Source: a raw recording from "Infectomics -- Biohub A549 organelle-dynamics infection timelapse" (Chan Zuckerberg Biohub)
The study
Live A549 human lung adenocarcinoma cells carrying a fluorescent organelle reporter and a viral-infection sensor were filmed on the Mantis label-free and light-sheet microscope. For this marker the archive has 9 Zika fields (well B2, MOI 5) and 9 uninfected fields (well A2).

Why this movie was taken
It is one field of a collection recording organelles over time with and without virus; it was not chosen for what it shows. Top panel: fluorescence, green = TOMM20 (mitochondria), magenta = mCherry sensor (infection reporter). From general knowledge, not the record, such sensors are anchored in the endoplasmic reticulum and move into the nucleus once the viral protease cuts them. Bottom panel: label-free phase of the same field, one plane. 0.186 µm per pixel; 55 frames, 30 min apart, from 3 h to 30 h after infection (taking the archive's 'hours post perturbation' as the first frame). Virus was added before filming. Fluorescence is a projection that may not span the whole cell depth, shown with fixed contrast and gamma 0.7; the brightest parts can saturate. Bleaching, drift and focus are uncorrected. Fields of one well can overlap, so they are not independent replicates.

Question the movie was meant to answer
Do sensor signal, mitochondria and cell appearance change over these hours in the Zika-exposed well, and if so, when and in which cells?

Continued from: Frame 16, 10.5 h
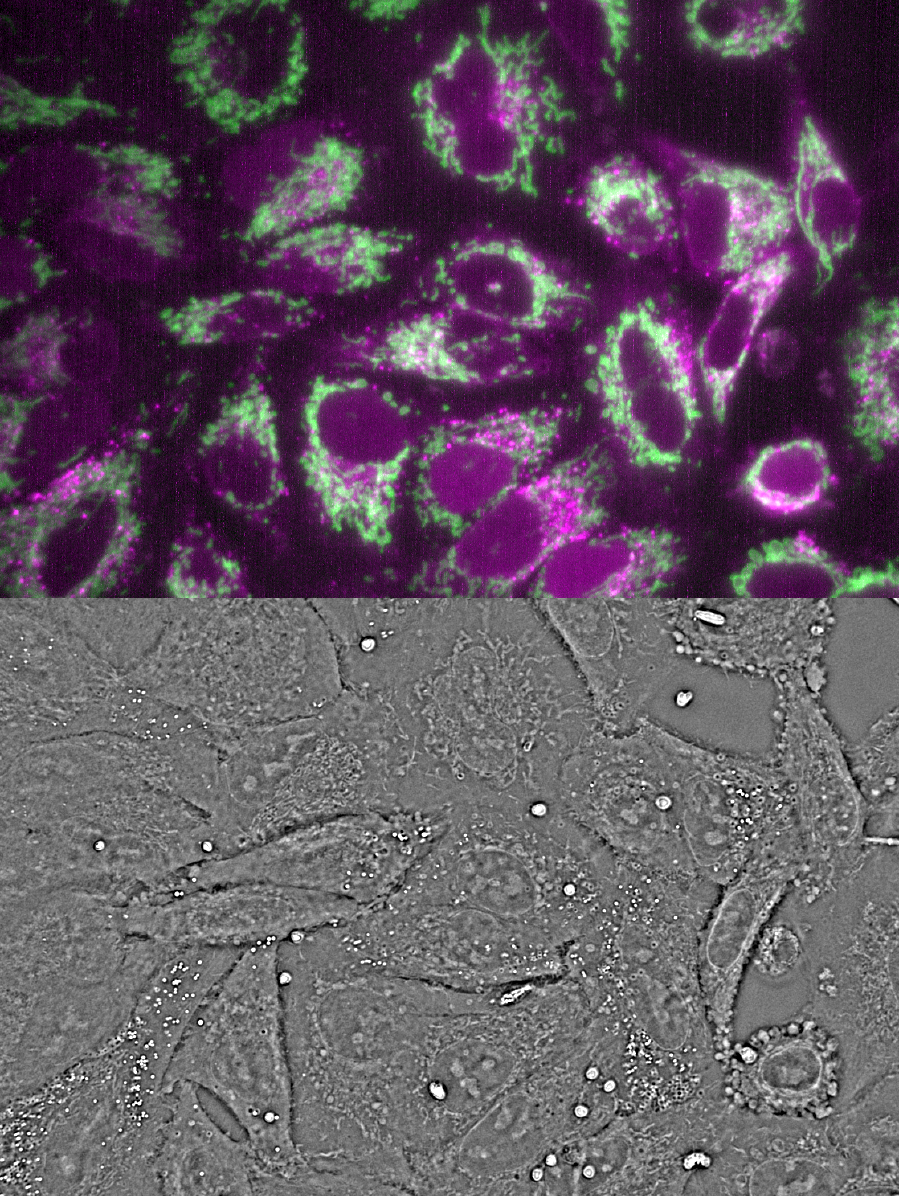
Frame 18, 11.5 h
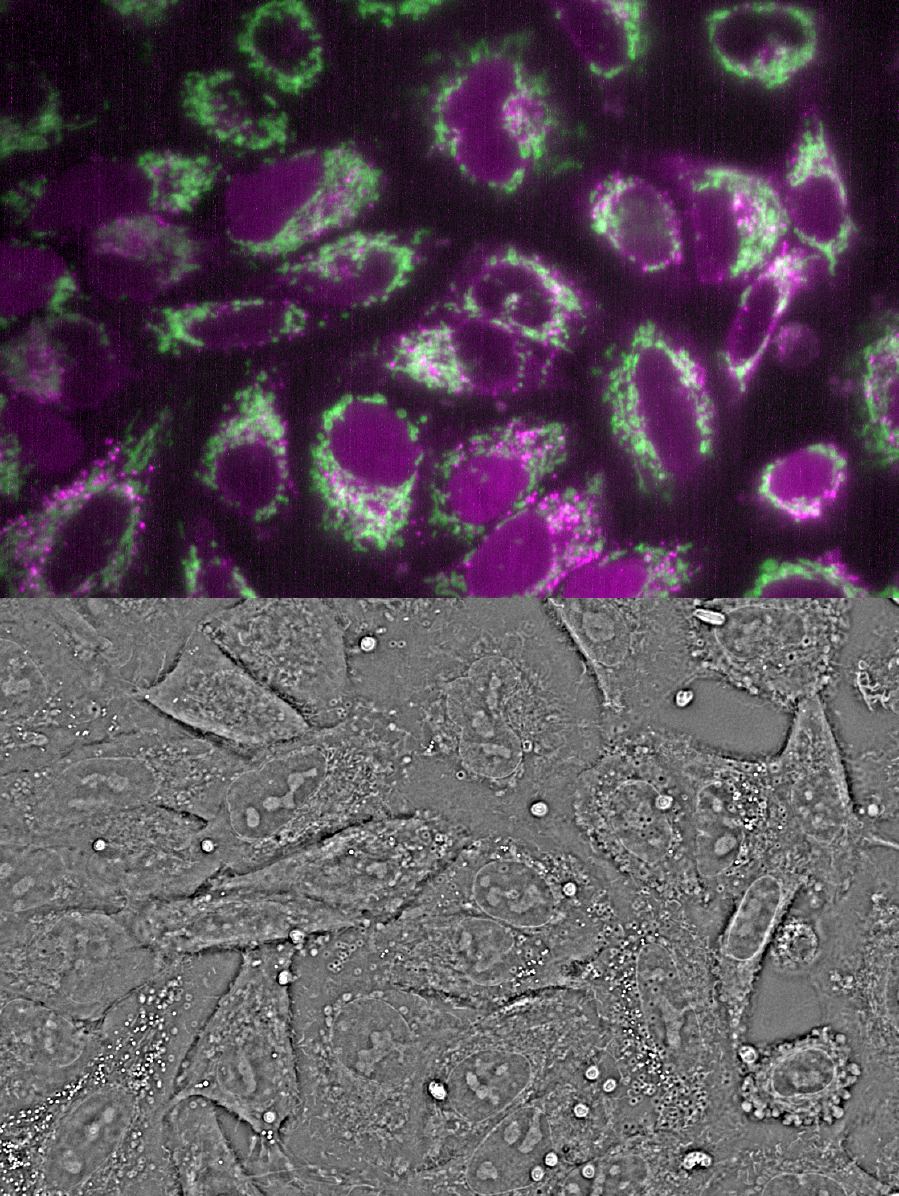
The sensor response strengthens and probably widens while the sheet keeps dividing. Nuclear mCherry climbs again in the three adjoining lower cells, the compact edge cell and the neighbour with a one-sided mitochondrial heap, and begins to rise in the cell with a lobed nucleus higher in the sheet. Nuclei in the cell with the central spot and the granule-rich cell at the lower left stay dark, so brightening remains selective. These nuclei gain while background mCherry falls, in uninfected fields as well as here, so continued protease release of mCherry fits better than sensor drift or a passing thickness change. Mitochondria in the brightening cells stay perinuclear and networked.

In the upper sheet, a flat cell rounds at 11.0 h within radial retraction fibres, then gives two daughters by 11.5 h, each with a small mitochondrial ring and little mCherry. This is the sixth clear division.

The bright central spot opens into a curled, TOMM20-positive shape, suggesting mitochondria in a nuclear fold or lying over the nucleus. The hollow loops in the elongated cell become less conspicuous, so that change may be reversible. Nucleoli sharpen in many cells together, probably a focus change.

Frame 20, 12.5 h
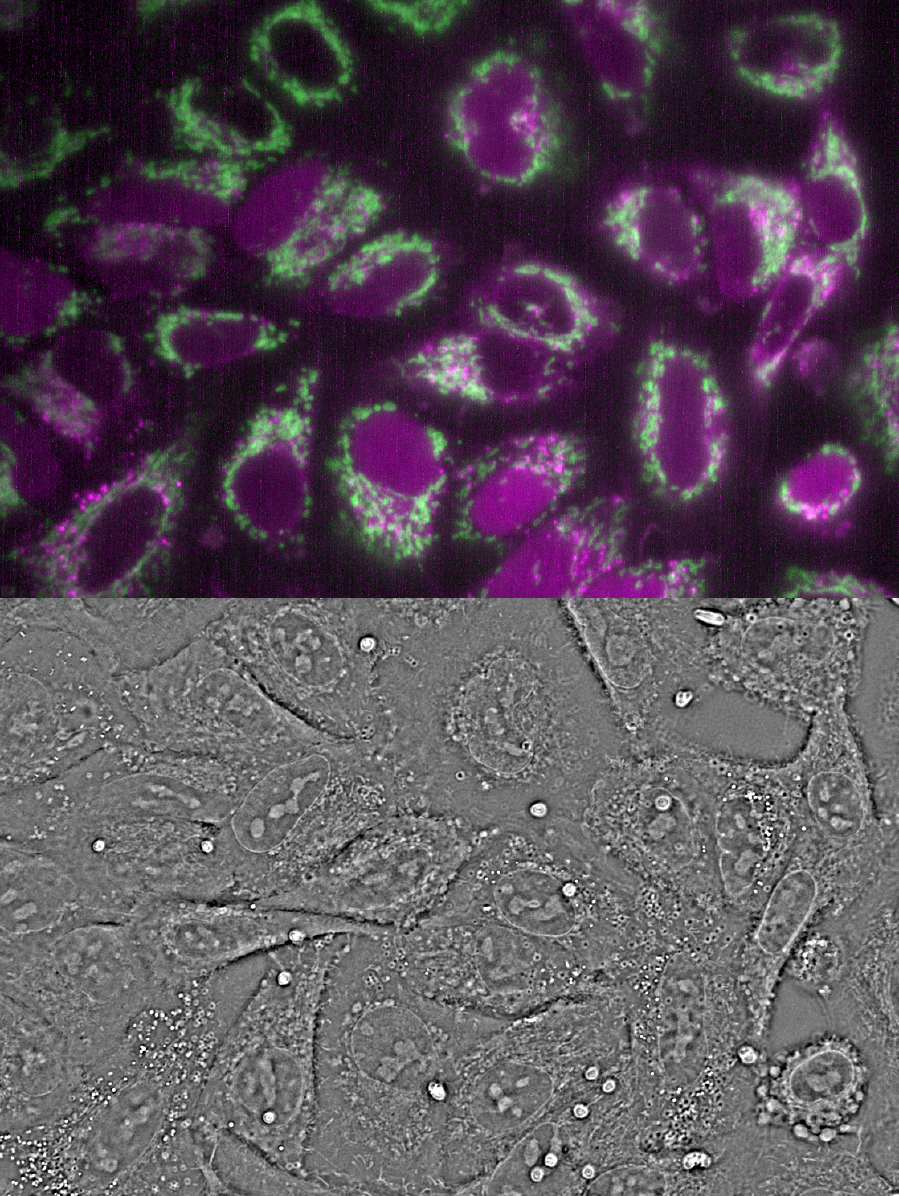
The sensor response deepens in the cells already responding. Nuclear mCherry climbs again in the compact edge cell and in the uppermost of the three adjoining lower cells. In the edge cell the rim around the nucleus also loses mCherry and now shows mainly TOMM20, so the nucleus overtakes its cytoplasm. That shift is what protease-freed sensor entering the nucleus should produce, and it fits better than extra expression alone. In another of the three cells, puncta dim while the nucleus stays bright, but focus or puncta movement could do that.

The central-spot and granule-rich cells keep dark nuclei despite mCherry in their cytoplasm. The newest daughters flatten with nucleoli visible and mitochondria in a ring or crescent; they carry so little mCherry anywhere that their dark nuclei say little about infection.

The edge cell's surface knobs swell into larger, rounded blebs, suggesting cortical stress, though this cell blebbed before its sensor rose. Its mitochondria remain around the nucleus, as do those of the other responders. In the central-spot cell, the curled mitochondrial structure breaks into smaller pieces, consistent with mitochondria lying over or folded into the nucleus.

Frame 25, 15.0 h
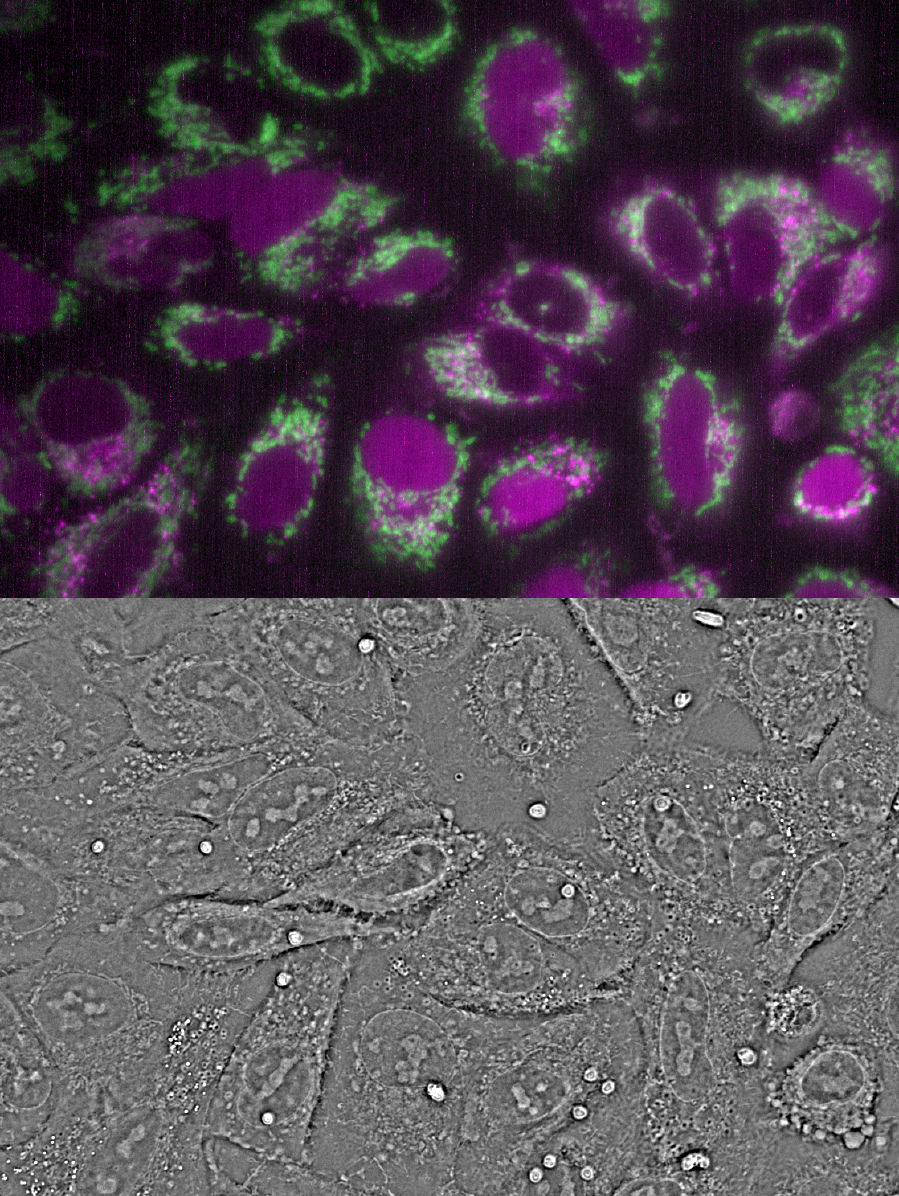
Nuclear mCherry keeps rising in the responding cells, as expected if viral protease goes on freeing sensor. The gain is gradual, clearest in the compact edge cell, the uppermost lower responder, the neighbour with heaped mitochondria and the lobed-nucleus cell, and an elongated nucleus beside them brightens more modestly. The other two lower responders slip out of view at the lower margin. The central-spot and granule-rich cells keep dark nuclei, so cells still differ in onset or infection; the newest daughters stay dark too, but carry little sensor. Responders keep TOMM20 networks around the nucleus, so rising signal is not yet accompanied by mitochondrial collapse.

The edge cell stays attached, and its blebs become concentrated on one side, which suggests local cortical stress rather than steady progress to death. Nearby, the spindle cell broadens and its mitochondria gather beside the nucleus as it spreads. Two mid-sheet cells instead narrow and thicken; added thickness could contribute to one's brighter nucleus.

At the upper margin a cell rounds at 13.5 h, with dispersed mitochondria, and a small mitochondrial ring follows at 14.0 h, probably another division.

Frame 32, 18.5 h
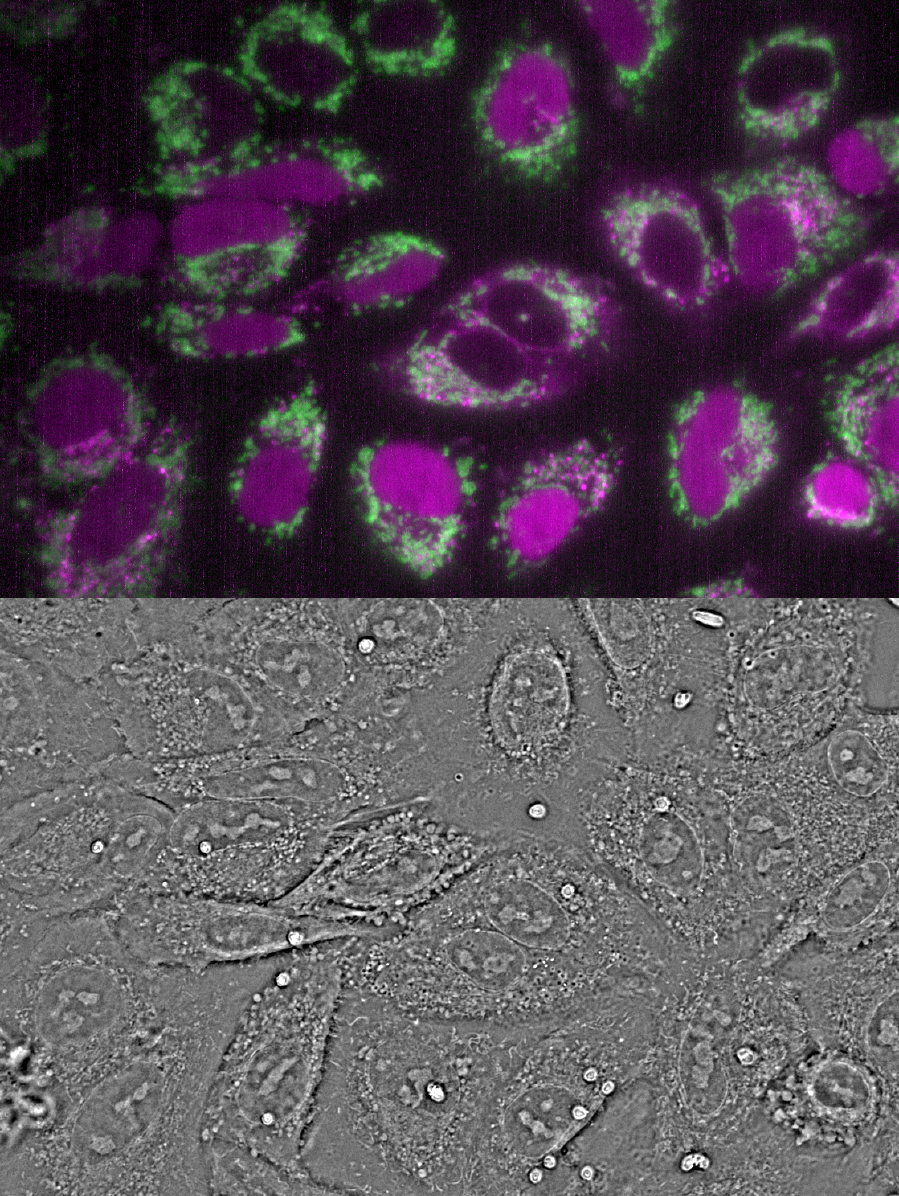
The responding cells keep gaining nuclear mCherry, consistent with continued viral protease cleavage. Signal stays strongest in the compact edge cell and the uppermost lower responder, and the heaped-mitochondria cell also brightens. The granule-rich cell at the sheet's lower left, dark until 15 h, now brightens along with its upper neighbour, suggesting later onset there. The central-spot cell and its neighbour keep dark nuclei and cytoplasmic mCherry, so sensor present in the cytoplasm does not simply leak into nuclei with time.

Some mitochondria at the margin of the heaped cell become rounded, a possible early sign of fragmentation or swelling, though its network persists. In the responder with the elongated nucleus, mitochondria gather on one side against an indented nucleus.

The lobed-nucleus cell becomes more compact, which could concentrate its signal. By 17 h, blebbed, refractile material appears at the left margin where a dim-nucleus cell had been, probably a dying or detaching cell, but drifting debris is possible. The small body beside the edge cell disappears. No new division is evident.

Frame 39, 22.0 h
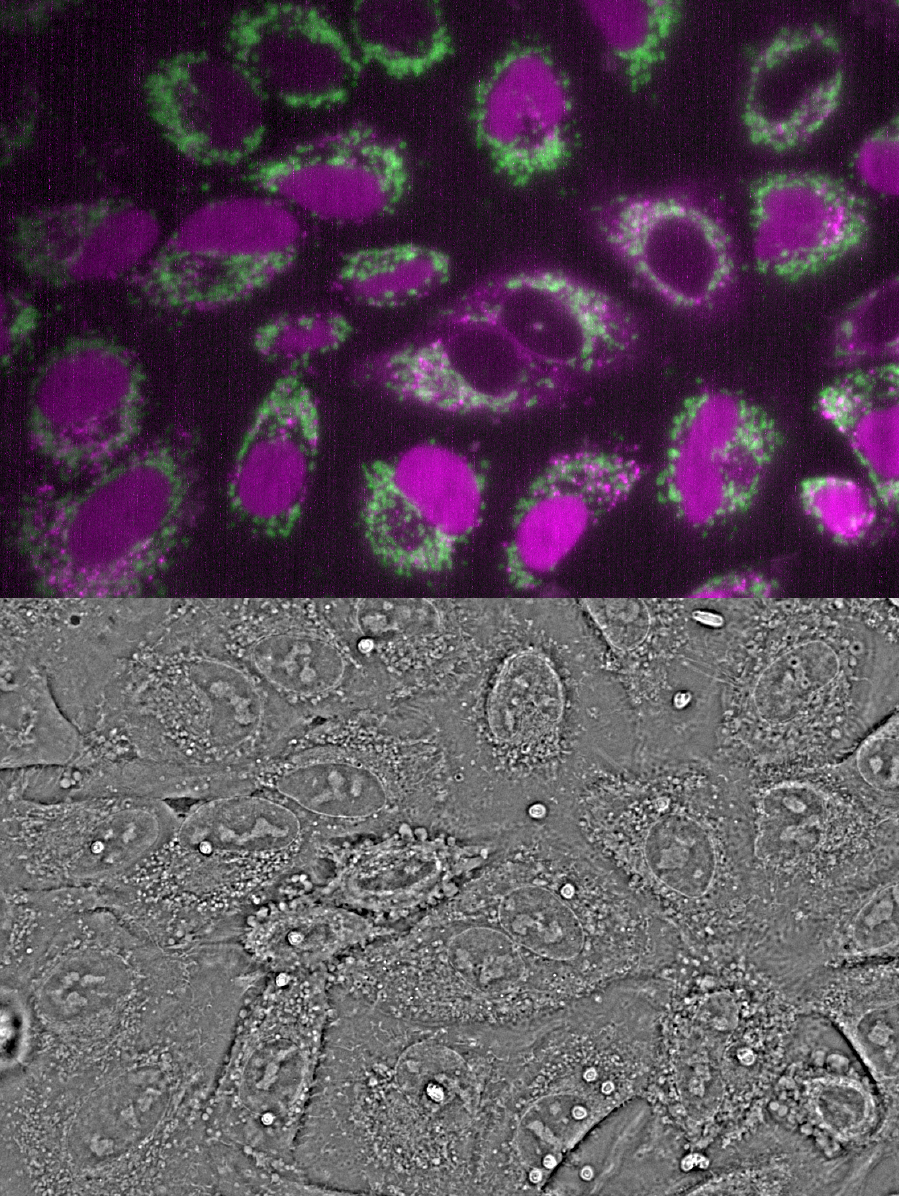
The responding cells are now changing shape as well as sensor state, although the central-spot pair stays spread with dark nuclei. In the two narrow mid-sheet cells, which carry moderate nuclear mCherry, the upper thickens and blebs, while the lower stays elongated until 21.5 h and then abruptly shortens into a knobbly body at 22 h. The pace suggests lost adhesion plus actomyosin contraction. Mitosis is unlikely in the lower cell, because its nucleus remains visible. The responder with the elongated nucleus sprouts surface vesicles from about 21 h. The edge cell's blebs wane near 20 h and then swell again on one side by 22 h while it stays attached, so blebbing alone does not mean death.

In the heaped cell, mitochondria thin into a sparse mesh around a paler area beside the displaced nucleus. The nucleus of the upper-right punctate cell becomes notched. In Zika-infected A549 cells, viral replication vesicles gather on one side of the nucleus (PMC13288479), which could crowd organelles like this, but no viral or ER marker confirms them here.

Nuclear mCherry still rises from 18.5 to 22 h, by about 10-20% in the early responders and by 40-50% in the late granule-rich cell and its neighbour, so the late starters are catching up.

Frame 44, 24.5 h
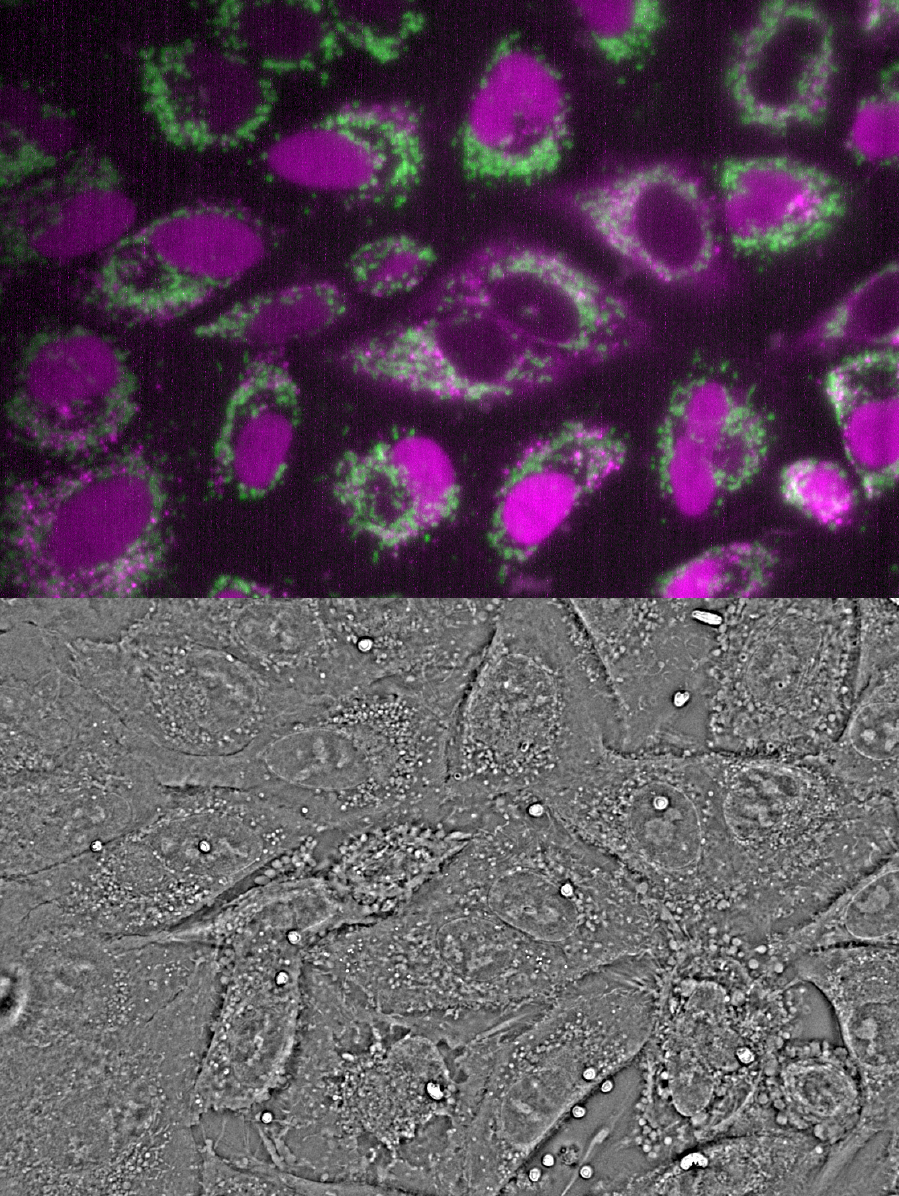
Several sensor-positive cells are reorganising around a zone beside the nucleus. In the responder with the elongated nucleus, a rounded, mitochondria-edged area presses on the nucleus, whose waist narrows into two connected lobes by 24.5 h. The heaped cell's mitochondria form a ring around a darker centre, and a similar hollow appears beside the nucleus of a responder in the left of the sheet. ER-derived replication compartments could displace mitochondria and indent nuclei like this. In Zika-infected A549 cells they cluster at the centrosome on one side of the nucleus (PMC13288479), so a viral and a centrosomal zone need not be alternatives; an enlarged Golgi zone is also possible. The central-spot pair keeps dark nuclei and shows no such remodelling.

The heaped cell retracts at 24 h, leaving a spiky margin that suggests weakening adhesion. By contrast, the lower narrow cell re-extends from 22.5 h into a smoother spindle, so its abrupt contraction was at least briefly reversible. Its upper neighbour stays blebbed and becomes more compact, yet keeps discrete mitochondria. Nuclear mCherry still gains about 20-25% in the uppermost lower responder, the lobed-nucleus cell and the punctate cell, but levels off in the elongated nucleus, so shape change and sensor gain are not in step.

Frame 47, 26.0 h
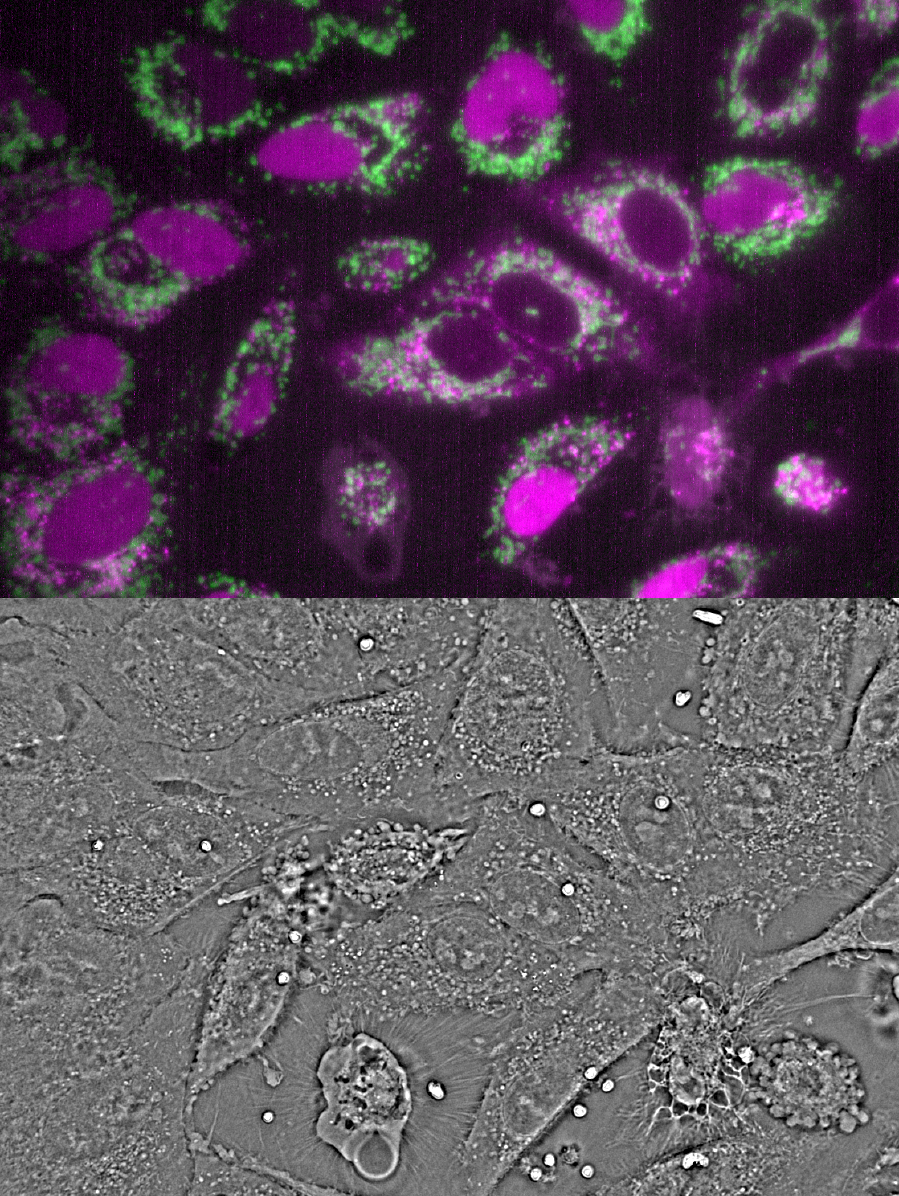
Several sensor-positive cells are now dying, mostly after hours with strong nuclear mCherry. The responder with the elongated, waisted nucleus contracts from 25.0 h. By 25.5 h its nuclear mCherry dims and spreads into the cell body while TOMM20 fades, leaving a frothy remnant at 26.0 h. The heaped cell keeps a bright nucleus until 25.5 h, then within half an hour loses nuclear mCherry, rounds among retraction fibres and swells a large bleb beside its fragmented mitochondria. Leakage through failing nuclear and plasma membranes probably explains both, so falling sensor here marks lysis, not clearance of infection. Lytic death or late apoptosis could do this.

The lower narrow cell's fluorescence vanishes by 25.5 h, leaving refractile debris, so its re-extension was only temporary. The bright-nucleus cell to the right of the compact edge cell pulls abruptly out of view by 26.0 h, leaving bare substrate crossed by fibres. The edge cell itself stays attached and blebbed; mitochondria and mCherry puncta now overlap its nucleus in projection, probably because it has rounded, and it shows no leakage.

The central-spot pair stays spread with dark nuclei, linking death to sensor activation. Yet the very bright uppermost lower responder survives, so brightness alone does not set timing.

